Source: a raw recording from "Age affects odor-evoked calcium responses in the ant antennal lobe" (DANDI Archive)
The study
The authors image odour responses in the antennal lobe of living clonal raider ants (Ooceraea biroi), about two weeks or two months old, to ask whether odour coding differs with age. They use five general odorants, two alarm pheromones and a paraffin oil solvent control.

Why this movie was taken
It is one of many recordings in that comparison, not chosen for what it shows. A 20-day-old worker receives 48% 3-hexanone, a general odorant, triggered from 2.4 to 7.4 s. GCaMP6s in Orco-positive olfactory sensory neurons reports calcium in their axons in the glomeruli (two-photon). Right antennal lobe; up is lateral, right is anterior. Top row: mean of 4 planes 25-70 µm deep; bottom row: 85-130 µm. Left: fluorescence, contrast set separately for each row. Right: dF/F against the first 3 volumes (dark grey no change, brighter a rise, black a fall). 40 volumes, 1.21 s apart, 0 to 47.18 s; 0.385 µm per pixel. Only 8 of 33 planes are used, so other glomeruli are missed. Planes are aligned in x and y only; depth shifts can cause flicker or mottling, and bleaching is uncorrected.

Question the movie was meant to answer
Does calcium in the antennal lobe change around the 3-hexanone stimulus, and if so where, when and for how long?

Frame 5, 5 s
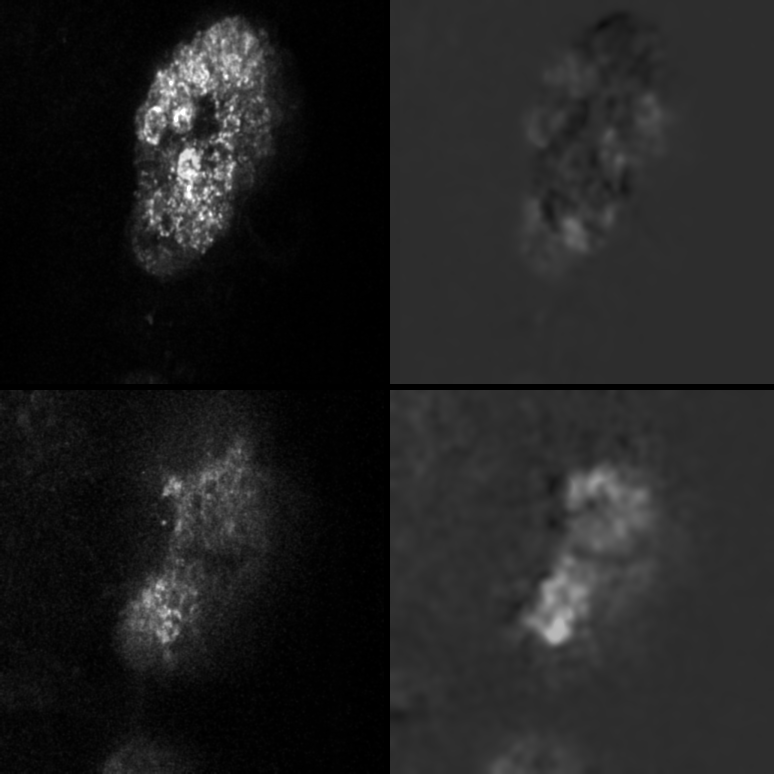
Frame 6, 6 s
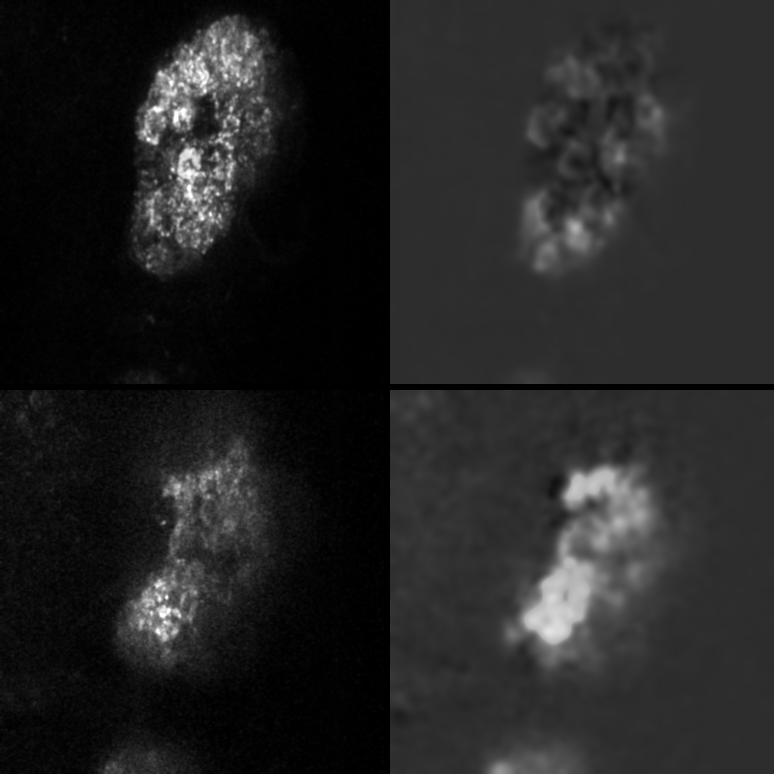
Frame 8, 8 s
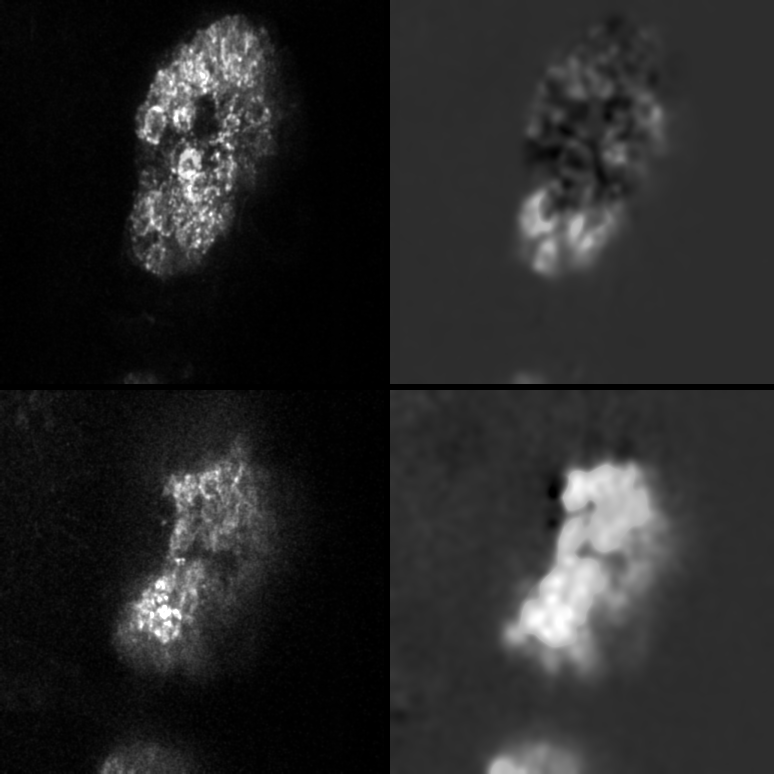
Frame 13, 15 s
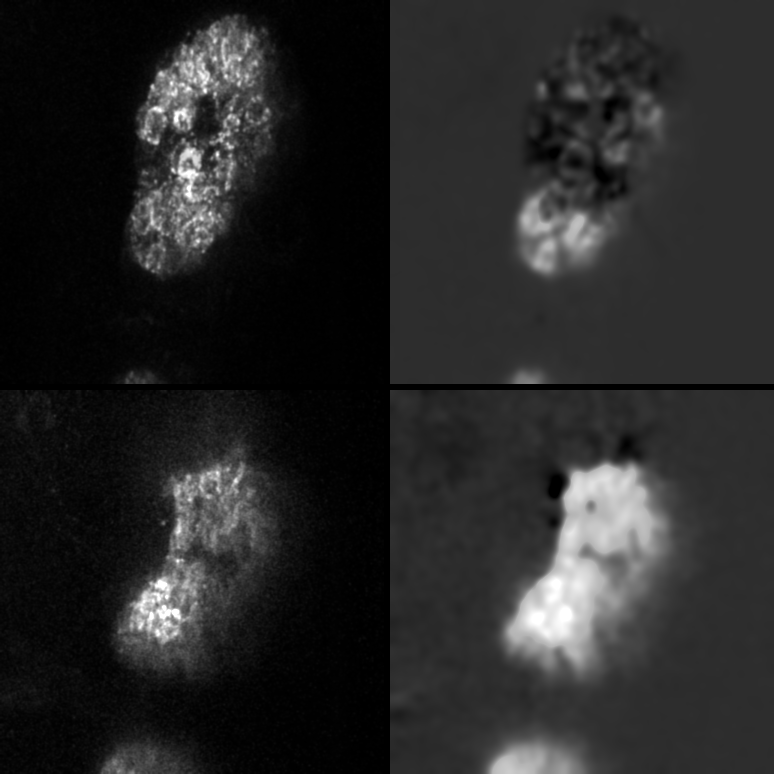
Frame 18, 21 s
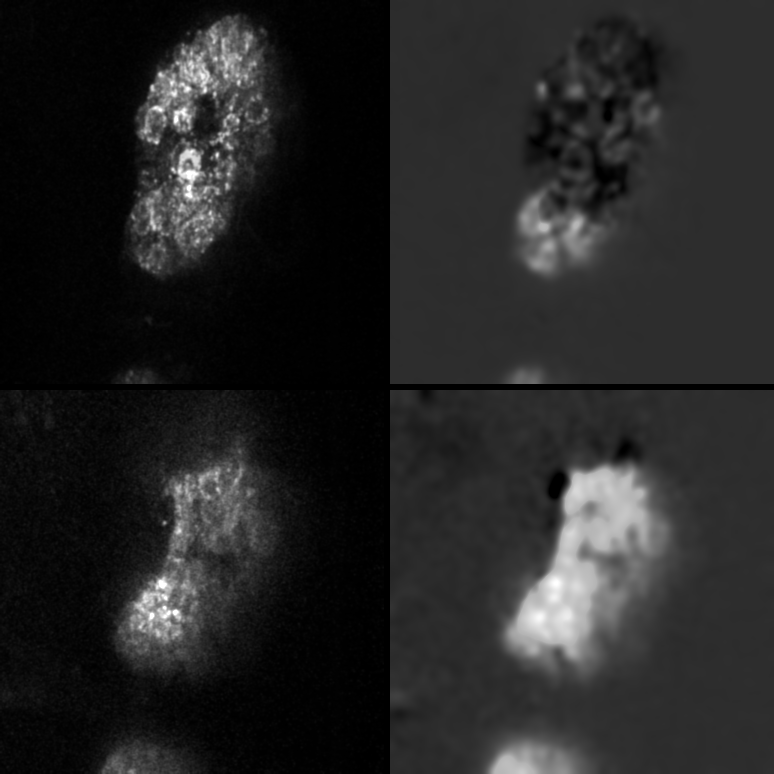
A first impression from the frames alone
A brightly labelled patch darkens as its neighbours rise, and never recovers. Frames: this patch is among the brightest deep structures at rest. It dims in raw fluorescence between 4 s and about 8 s, while adjacent terminals climb. In dF/F a small dark spot at 6 s becomes a sharp black oval that stays black to 47 s, when neighbouring terminals have lost most of their rise. The fall therefore starts with the response but does not reverse with it. Established: odorants can inhibit some receptor neurons, and presynaptic inhibition can lower terminal calcium. Inference: long suppression of tonically active inputs is possible, but a reversible odour effect should relax with the excitation. A lasting depth shift of a small bright object, or damage or bleaching of a brightly labelled spot, explains persistence at least as well. A similar spot in the second 3-hexanone trial, recorded in the summary, makes it worth checking.

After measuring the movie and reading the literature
A resting-bright ant smell input goes dark
In one ant, a small patch of smell-nerve endings that was bright at rest faded in both trials with 3-hexanone while its neighbours lit up, but the recording cannot yet separate real silencing from the patch slipping out of the imaged depths.

Two tests this claim needs cannot be run here: adding up the patch over all 33 planes, and a solvent trial. One test I could run came out partly against it.

What is seen. In one ant, a small patch behind the deep lateral field, the brightest compact object at rest, fades in raw fluorescence. Its posterior half falls to 0.74 of rest near 10 s, 0.55 near 18-20 s and 0.30 at the end. Among the 30 strongest deep objects it ends lowest. The anterior edge is masked by a rising neighbour, so the reader's early timing holds only for the posterior half. The fading repeats in the same ant's second 3-hexanone trial, 2 of 2, although that trial also shifted in depth. Because the patch starts bright in all three trials of this ant, the loss is reversible, which rules out permanent damage whatever the trial order.

Why it might be calcium. Landmarks within about 4-15 µm keep their pattern to the end, and so does the top panel, while the patch loses its pattern. With 4-methyl-3-heptanol the patch pattern persists at 0.92-0.95 despite larger drift. In the second 3-hexanone trial the patch is already fading at f5-6, when the top panel has barely changed.

Why it might be movement. Each panel averages four planes 15 µm apart, so an object about 10 µm across can slip between them; the averaging could have produced this. A spot and a strand dip during the response. From f8 a small bead lights up and stays lit at the lobe edge in the top panel, 8 µm from the patch; its total gain is close to the patch's loss, though it is eight times smaller in area. In the 4-methyl-3-heptanol trial the patch itself weakens late, from 0.68 to 0.40 in main-movie units, more than its column, and more in frames that match the main movie's depth. My depth-matched control is therefore weaker than it first looked.

I put real suppression at about 45% and local displacement at about 45%. The first reader's caution about depth stands; the suggestion of damage does not.

What is untested: the cause. Inhibition at the receptor and inhibition of terminals by local neurons look the same here. Odour inhibition of sensory neurons is established in flies, including in glomerular calcium (PMC5676773), and inhibitory calcium responses are known in carpenter ant projection neurons (PMC2841603). If real, the new part is the depth and length of the fall in ant sensory axons. The source paper reports only a very small propionic acid deflection, and its maximum projections would tend to hide this patch. The raw 33-plane files would settle it.

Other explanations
1. Local, non-rigid displacement of the patch out of the sampled planes (15 µm apart): about 45%. For: the lasting bead, the transient spot and strand dips, depth sensitivity before odour, late weakening without 3-hexanone, and visible depth shift in the repeat trial, where a ring glomerulus also fades and top-panel structure falls to 0.76. Against: landmarks 4-15 µm away return and keep their pattern; no patch-shaped object appears in the top panel; in the repeat trial the patch amplitude is already 0.70-0.55 at f5-6 while top structure is 0.93-0.90. A rigid shift alone is unlikely.
2. Damage or permanent bleaching: about 3%. The patch starts bright in 3 of 3 trials of this ant, and since 2 of them lose it, whichever came second started bright again, so the loss is reversible whatever the trial order. Top panel at the same xy ends at 0.98.
3. Ordinary bleaching adding to the fall: likely, but small (top panel 0.95 at end in this movie, 0.84 in the 4-methyl-3-heptanol trial).
4. dF/F display or baseline artefact: about 2%; the loss is in raw fluorescence.
5. Mechanical or airflow effect on a tonic input: about 5%; untested without solvent, though the patch dipped to about 0.7-0.8 at 8-13 s and recovered by about 15 s with 4-methyl-3-heptanol.

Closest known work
PMC5676773 (opened at passages), nearest: in Drosophila, odours inhibit tonically active olfactory sensory neurons by closing constitutively open receptors, confirmed in glomeruli with GCaMP6m. Same: odour lowers sensory-axon calcium below rest. Differs: fly; no suppression lasting tens of seconds in the passages read.
PMC2841603 (opened at passages): Camponotus fellah antennal lobe, 12% of responses inhibitory and slower than excitation. Same: ant, aliphatic odours including ketones. Differs: projection neurons, 1 s odour, minimum by about 1 s after offset.
PMC11265976 (source, opened): small propionic acid deflections only.
PMC4994068 (not opened, abstract): presynaptic GABA receptors temper sustained responses in fly sensory terminals; candidate mechanism.
PMC13733831 (opened, only a short text available; no match). PMC10334690 (tried as a possible id for earlier ant work) is not in the open collection.
Left as new, if real: an ant, sensory axons, 3-hexanone, near-complete fall, lasting to the end of a 47 s recording.

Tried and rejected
Whole-mask mean as the readout: misleading, a rising neighbour overlaps it. Spot as sole depth monitor: it dips and recovers, showing motion but not the end state. Depth-matched control from the 4-methyl-3-heptanol trial: first read as strong; on absolute amplitude it weakened, so I downgraded it. Fluorescence transferred to the top panel: not at the patch's own xy (net change negative), but a lasting bead 8 µm away gains a similar total; its small size argues against identity, and it is left as evidence for local displacement. Homologue in other ants: two young ants shift too much (late top-panel correlation 0.56, 0.58); in the 60-day ant a similarly placed cluster stays at about 0.8-1.16, identity unproven. Trial order: not in the record.

